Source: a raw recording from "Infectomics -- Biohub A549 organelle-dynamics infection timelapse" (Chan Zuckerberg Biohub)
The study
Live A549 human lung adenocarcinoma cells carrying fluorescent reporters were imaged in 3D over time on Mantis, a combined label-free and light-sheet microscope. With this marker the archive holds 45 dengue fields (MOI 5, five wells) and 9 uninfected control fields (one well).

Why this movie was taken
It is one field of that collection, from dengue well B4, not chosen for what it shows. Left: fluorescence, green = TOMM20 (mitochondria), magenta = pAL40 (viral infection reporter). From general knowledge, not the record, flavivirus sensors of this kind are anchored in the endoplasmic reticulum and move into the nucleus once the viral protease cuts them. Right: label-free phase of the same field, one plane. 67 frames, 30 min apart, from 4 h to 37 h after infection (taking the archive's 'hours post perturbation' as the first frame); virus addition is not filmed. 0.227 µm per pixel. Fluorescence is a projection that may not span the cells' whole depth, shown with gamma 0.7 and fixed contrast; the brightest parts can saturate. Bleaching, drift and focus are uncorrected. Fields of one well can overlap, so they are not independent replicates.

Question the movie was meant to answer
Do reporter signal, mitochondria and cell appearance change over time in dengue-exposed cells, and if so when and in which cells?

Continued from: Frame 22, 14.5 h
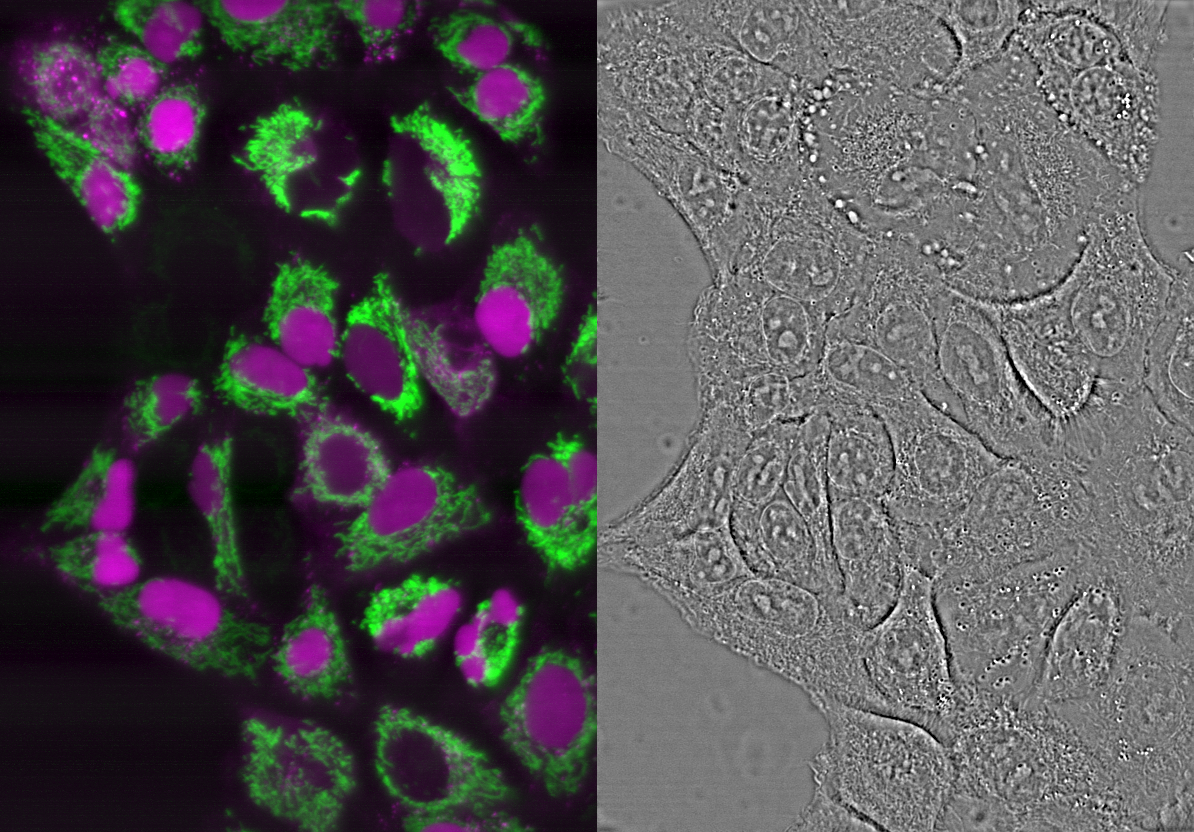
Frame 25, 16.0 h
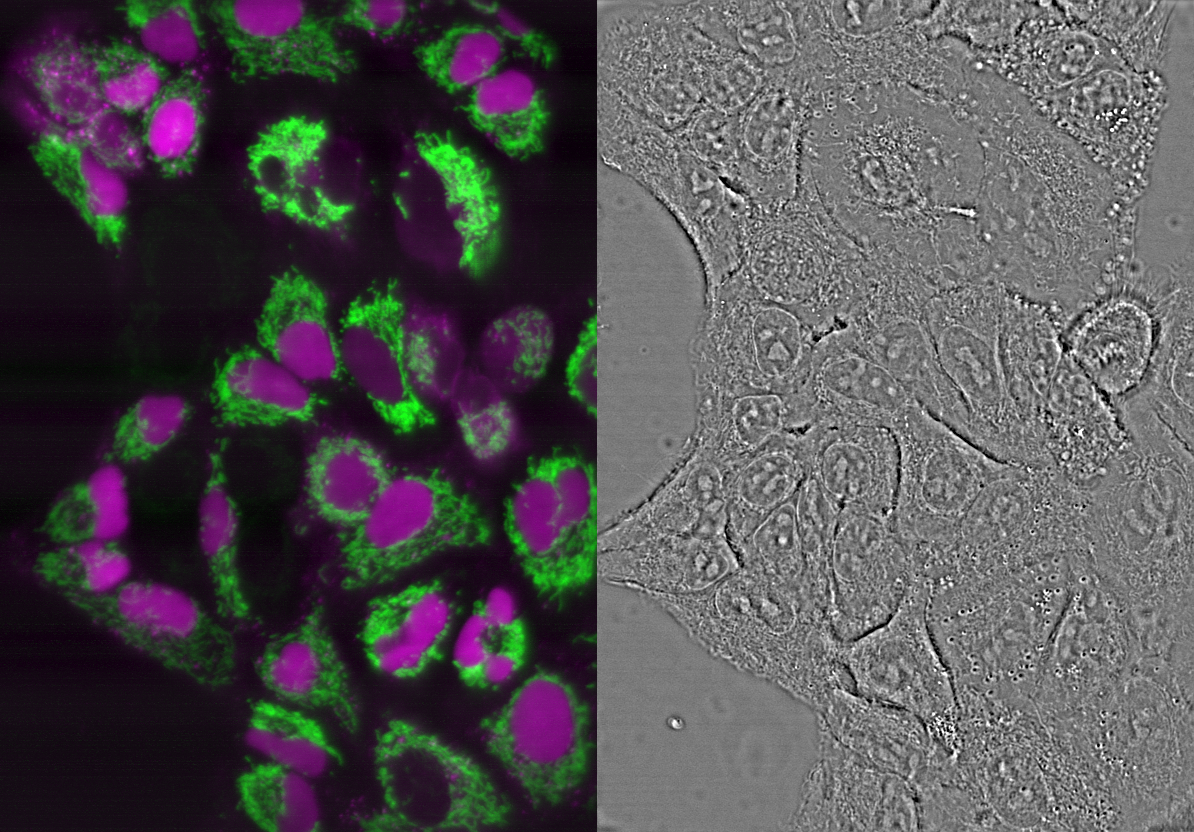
Division now separates the two pAL40 states again. The mid-island cell with mostly cytoplasmic pAL40 did enter mitosis: it is two daughters by 15.0 h, which respread by 16 h with nuclei still only faintly filled. The lower-edge responder rounds and divides too, but its daughters have bright nuclei by 15.5 h. Re-formation of the envelope therefore does not by itself load the nucleus. The mother's pool of cleaved, importable sensor probably sets the outcome, though the first pair could still fill late.

A bright-nucleus responder beside the cytoplasmic pair follows. Its nuclear pool is intact at 15.5 h but dispersed at 16 h, when the cell is round and phase shows a central bar, probably chromosomes at metaphase.

The giant cell's daughters keep a bright thin bar between them in phase, probably the midbody bridge, so abscission may be unfinished. One extends TOMM20-labelled mitochondria farther around its nucleus; the other's remain on its outer side. Neither shows mitochondrial collapse.

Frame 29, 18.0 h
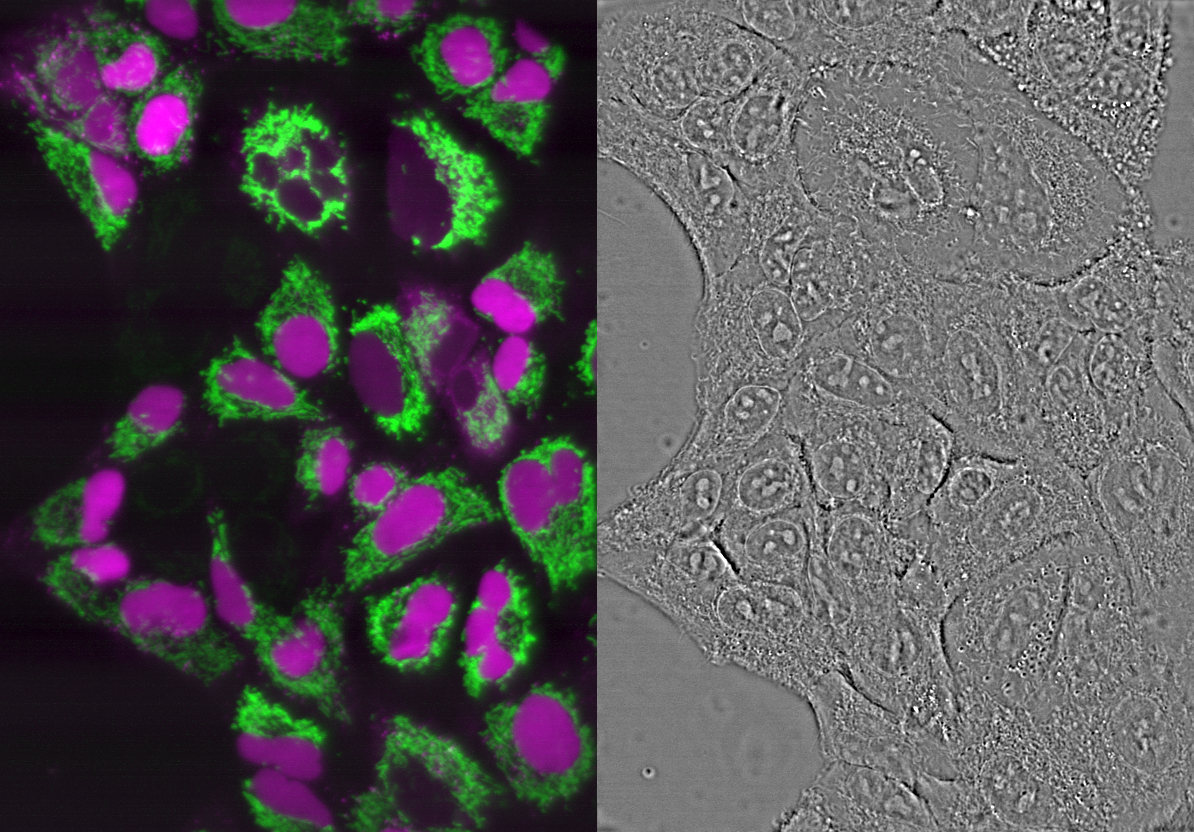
Cell division continues to test the reporter, and cleaved sensor still behaves as a stable pool inherited through mitosis. The metaphase responder has split by 16.5 h, and its daughters' nuclei refill with pAL40 by 17.0–17.5 h. Another responder, at mid-island, is round with its nuclear pool dispersed at 17.0 h, is two cells by 17.5 h, and its daughters' nuclei are already filled. The neighbouring cytoplasmic-pAL40 pair stays unfilled about 3 h after dividing, so late filling is now less likely; these cells are probably uninfected or below detection. A nearly reporter-dark cell near the free edge also divides at 16.5 h.

The giant cell's daughters now differ. Mitochondria in one weave between several rounded, TOMM20-free compartments, where phase suggests multiple nuclear outlines; the other has one large nucleus. A lobed or fragmented nucleus after chromosome missegregation is likely, though vacuoles remain possible. The bar between them shrinks to a small spot, consistent with abscission. Mitochondria elsewhere remain filamentous.

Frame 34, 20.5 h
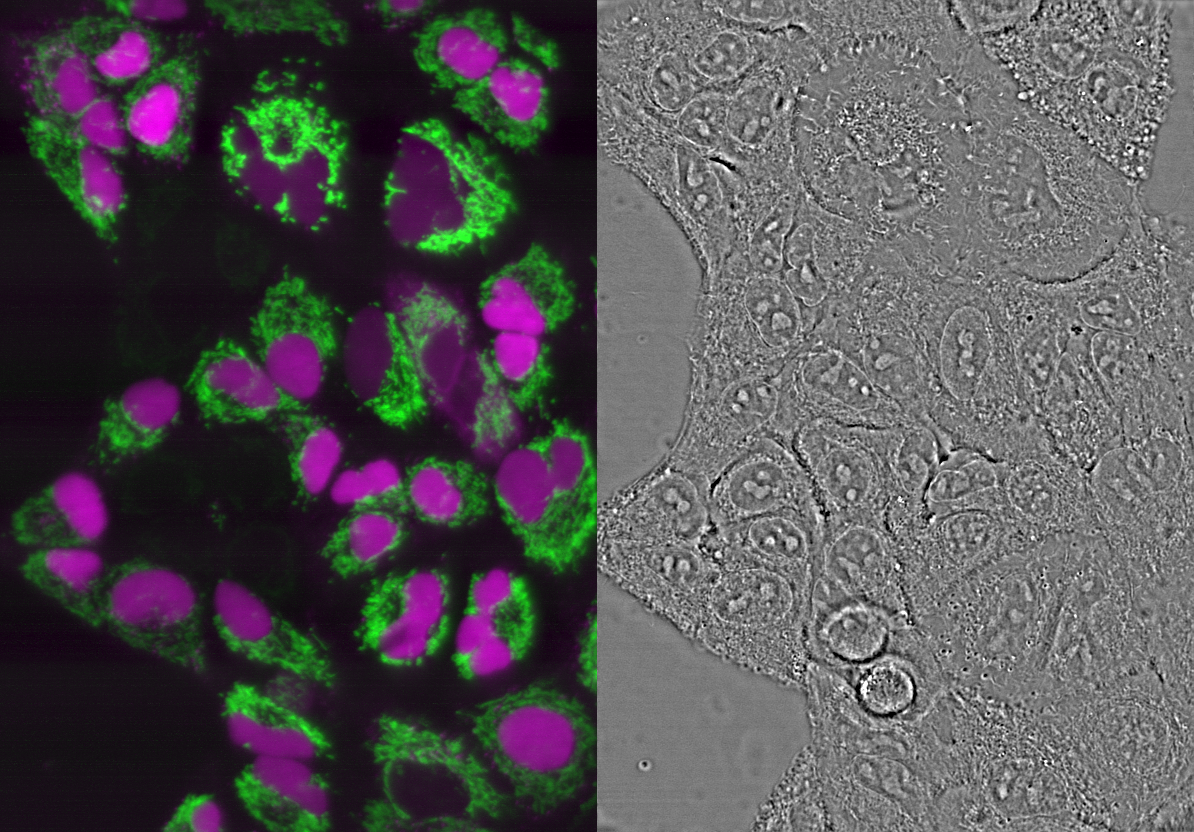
Fresh sensor cleavage is now the best explanation in the granular group at the island's upper left. Its two mainly cytoplasmic cells gradually fill their nuclei: nuclear pAL40 rises by about 40% in one of them over this interval while its cytoplasm clears, at least 5 h after their mother divided, so envelope re-formation alone cannot explain it. The giant cell's daughters begin the same change, their nuclei becoming evenly filled as the perinuclear signal fades. The mid-island cytoplasmic pair still has weakly filled nuclei.

Responders keep dividing. The large lower mid-island one disperses its nuclear pool at 19.5 h, is two cells with partly filled nuclei by 20.0 h, and has filled nuclei at 20.5 h, so re-import takes about half an hour. The small responder beside the left-edge cell's lower neighbour loses its nuclear signal by 20.0 h, when phase shows one rounded cell there, then two at 20.5 h. This is probably another division, with the cells lifted partly beyond the fluorescence depth, though death is not excluded.

In the giant cell's abnormal daughter, mitochondria gather on one side while the compartments crowd together on the other. They fill with pAL40 in step with the sister nucleus, favouring nuclear lobes over vacuoles.

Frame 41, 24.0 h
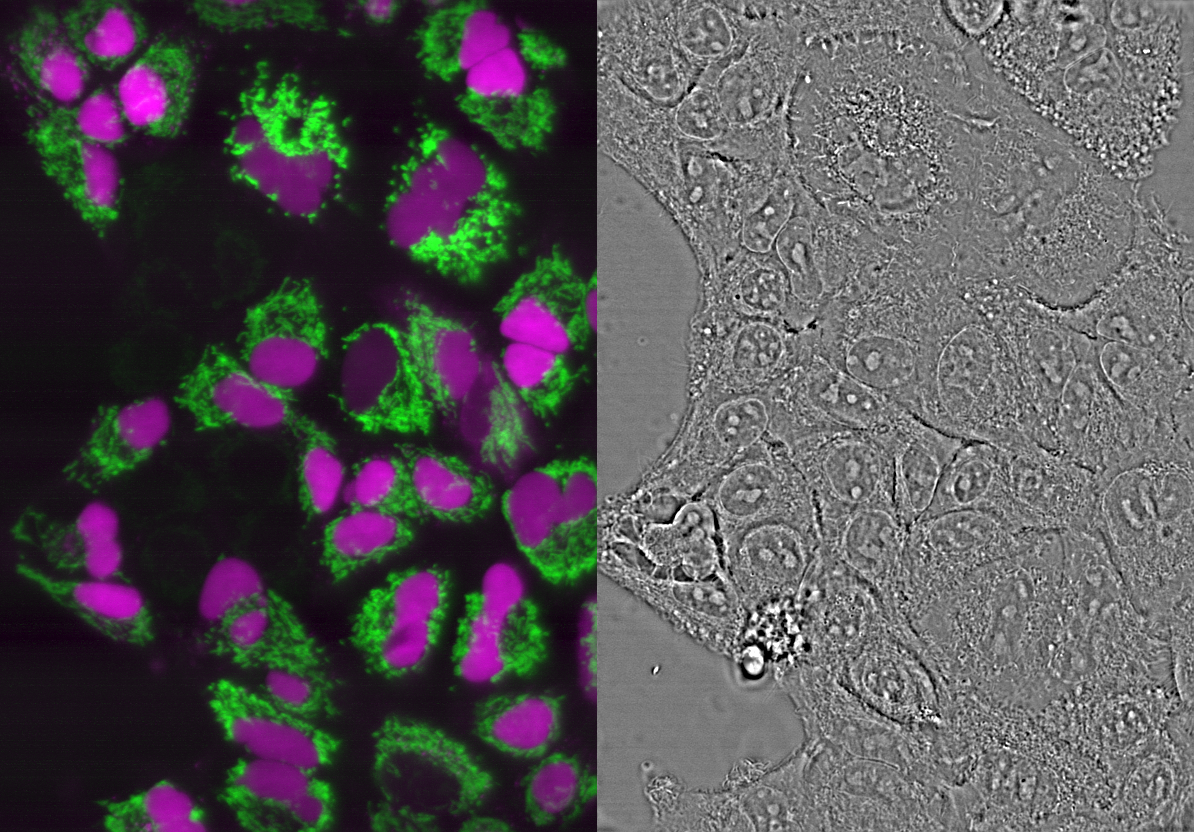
The first clear death in this field hits a responder, the left-edge cell's lower neighbour. Between 20.5 and 21.0 h its large pAL40-filled nucleus gives way to a small round remnant as phase shows violent blebbing; by 21.5 h its signal is nearly gone, and a refractile cluster remains. Such fast blebbing and shrinkage fits apoptosis, probably caspase-driven. Dengue may be the trigger, but one death cannot show it. The left-edge daughters beside it then draw in, with thin, TOMM20-labelled tails and a lobed nucleus in one; this could be stress or reshaping around the lost neighbour.

Death is not the common outcome yet. The rounded pair was dividing: both daughters have filled nuclei at 21.0 h. A lower-right responder also divides between 22.0 and 23.0 h.

Cleavage probably continues. The granular group's cytoplasm clears as its nuclei fill. The giant cell's daughters now switch clearly as well, the single nucleus of one being about three times brighter than at 18 h. One cell of the mid-island cytoplasmic pair also fills its nucleus, roughly 8–9 h after division, so my "probably uninfected" reading weakens. Most surviving cells keep threadlike mitochondria, but those of the giant cell's daughters look shorter and more dotted.

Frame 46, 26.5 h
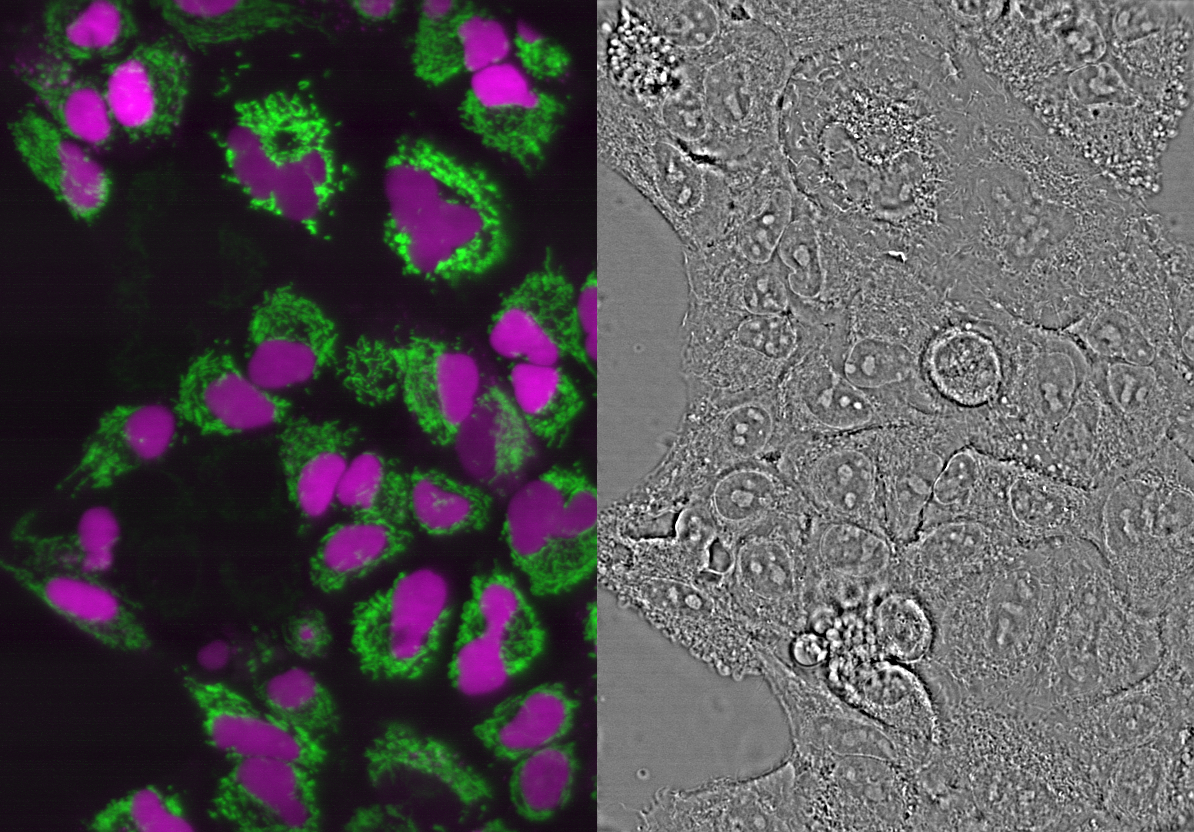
Death is spreading among the responders. One of the granular group's pAL40-filled nuclei is still present at 26.0 h but gone by 26.5 h, leaving a refractile, blebbing cluster in phase, about six hours after that group filled its nuclei. Beside the first dead cell's debris, a responder draws in at 26.0 h; by 26.5 h its large nucleus is a small, dim remnant. The smaller nucleus touching it ends in a rounded body ringed by TOMM20, so one binucleate cell or two neighbours may be lost. Blebbing and collapse within about an hour again suggest apoptosis. Late infection probably contributes, but most labelled cells now have filled nuclei, so the link is weak. Neighbour signals or shared stress are possible too.

A weakly reporting, strongly TOMM20-labelled mid-island cell instead loses its nuclear outline at 26.0 h, scatters its mitochondria and rounds smoothly without blebs, probably entering mitosis. Most surviving responders keep threadlike mitochondria, so no field-wide mitochondrial collapse precedes these deaths.

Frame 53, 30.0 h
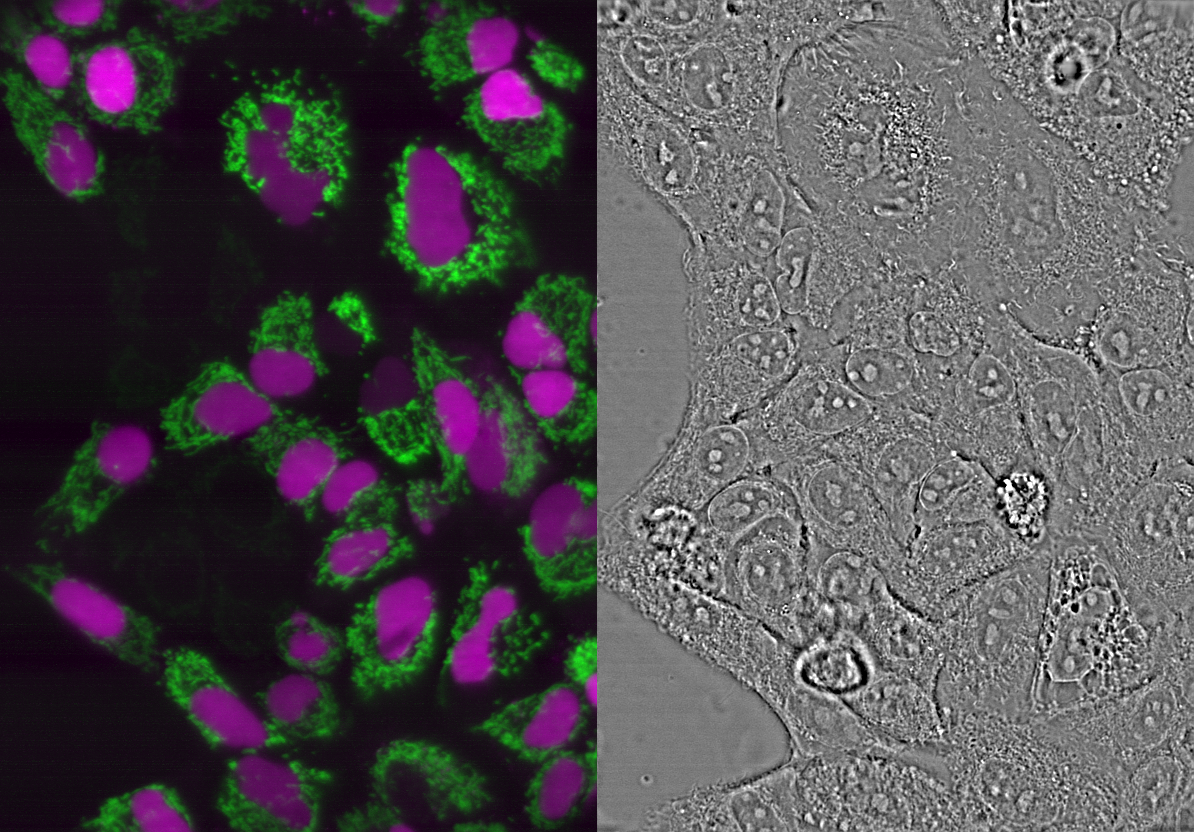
Death continues among the responders, but the cells take different routes. One left-edge daughter still has its lobed nucleus at 27.5 h, then rounds and blebs with a shrunken nucleus at 28.0 h, and its signal is gone by 29.0 h while its sister survives. At mid-island a small pAL40-filled nucleus, intact at 29.0 h, collapses by 29.5 h into a refractile remnant, again apoptosis-like.

The neighbouring cell with the dumbbell nucleus differs. Between 28.0 and 29.0 h its cytoplasm fills with vacuoles, and its TOMM20 network breaks into dots and gaps on one side, yet its nucleus keeps pAL40. Swollen ER or endosomes, from viral remodelling or stress, could be pushing mitochondria aside; whether the cell is being damaged cannot be told yet.

Switching is not over: the second cell of the mid-island cytoplasmic pair starts to fill its nucleus, more than 11 h after division. I was wrong that the rounded, TOMM20-ringed body might be a dying cell: it respreads with a pAL40-filled nucleus, whereas the dim remnant beside it fades. The rounded mid-island cell divides at 27.0 h, leaving weakly reporting daughters.

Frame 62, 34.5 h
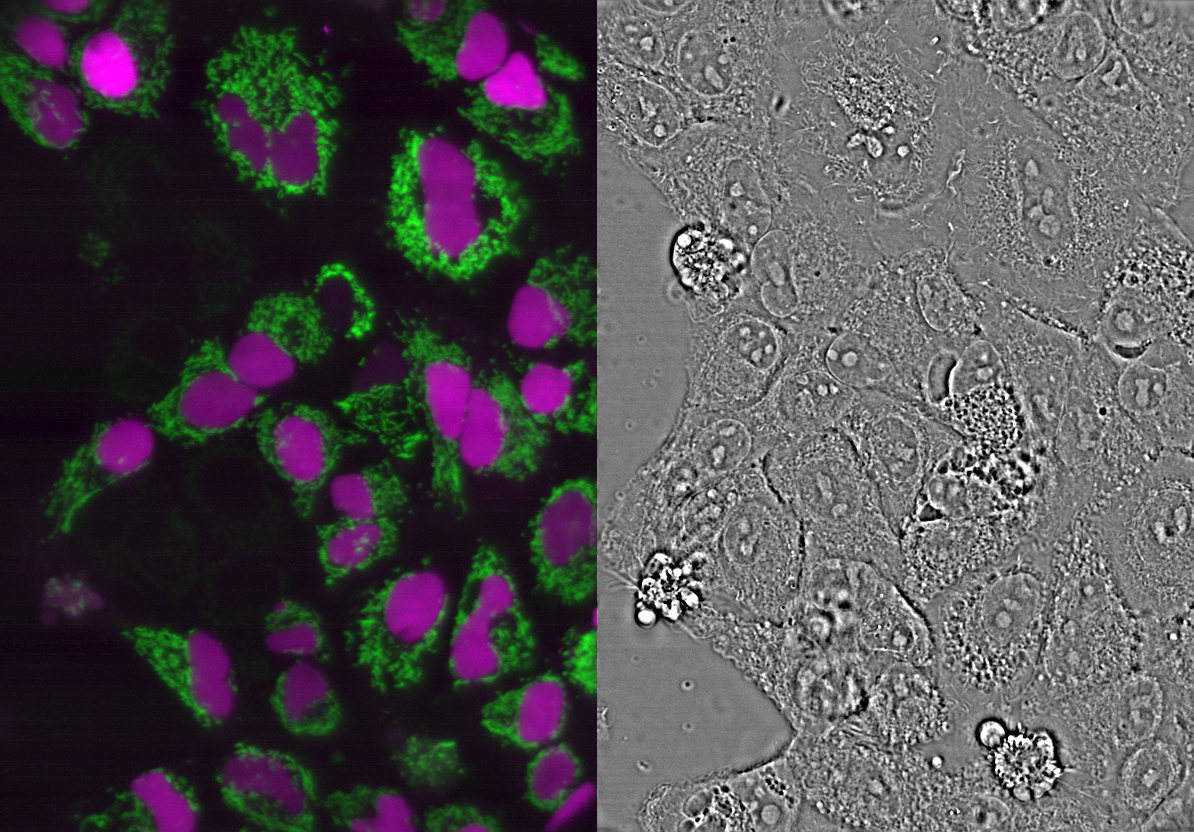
Death now reaches cells that never visibly switched the sensor. The left-edge responder, the surviving daughter, follows the usual course: its nucleus is intact at 31.5 h but fragmented and dim in a blebbing body by 32.0 h, and a TOMM20-labelled cell cut by the upper edge of the view has blebbed away at 30.5–31 h. By 33.5 h, however, a nearly reporter-dark cell at the upper free edge becomes a refractile, blebbing cluster, and by 34.0 h a TOMM20-rich lower cell with a dark nucleus collapses. Low reporter expression could hide infection, but shared stress or signals from neighbours remain possible, so nuclear pAL40 alone does not predict death.

The dumbbell-nucleus cell recovers: its large vacuoles shrink by about 32 h and TOMM20 threads refill the gaps, so the swelling was reversible. Other cells vacuolate meanwhile: a filled responder beside the mid-island corpse, a right-edge responder that swells with vacuoles between 32.5 and 33.0 h, and a weakly reporting mid-island daughter whose mitochondria spread into a loose mesh. Swollen ER or endosomes probably displace them. The second cell of the mid-island pair is now nearly as filled as its sister, a very late switch. Most surviving responders keep filled nuclei and threadlike mitochondria.

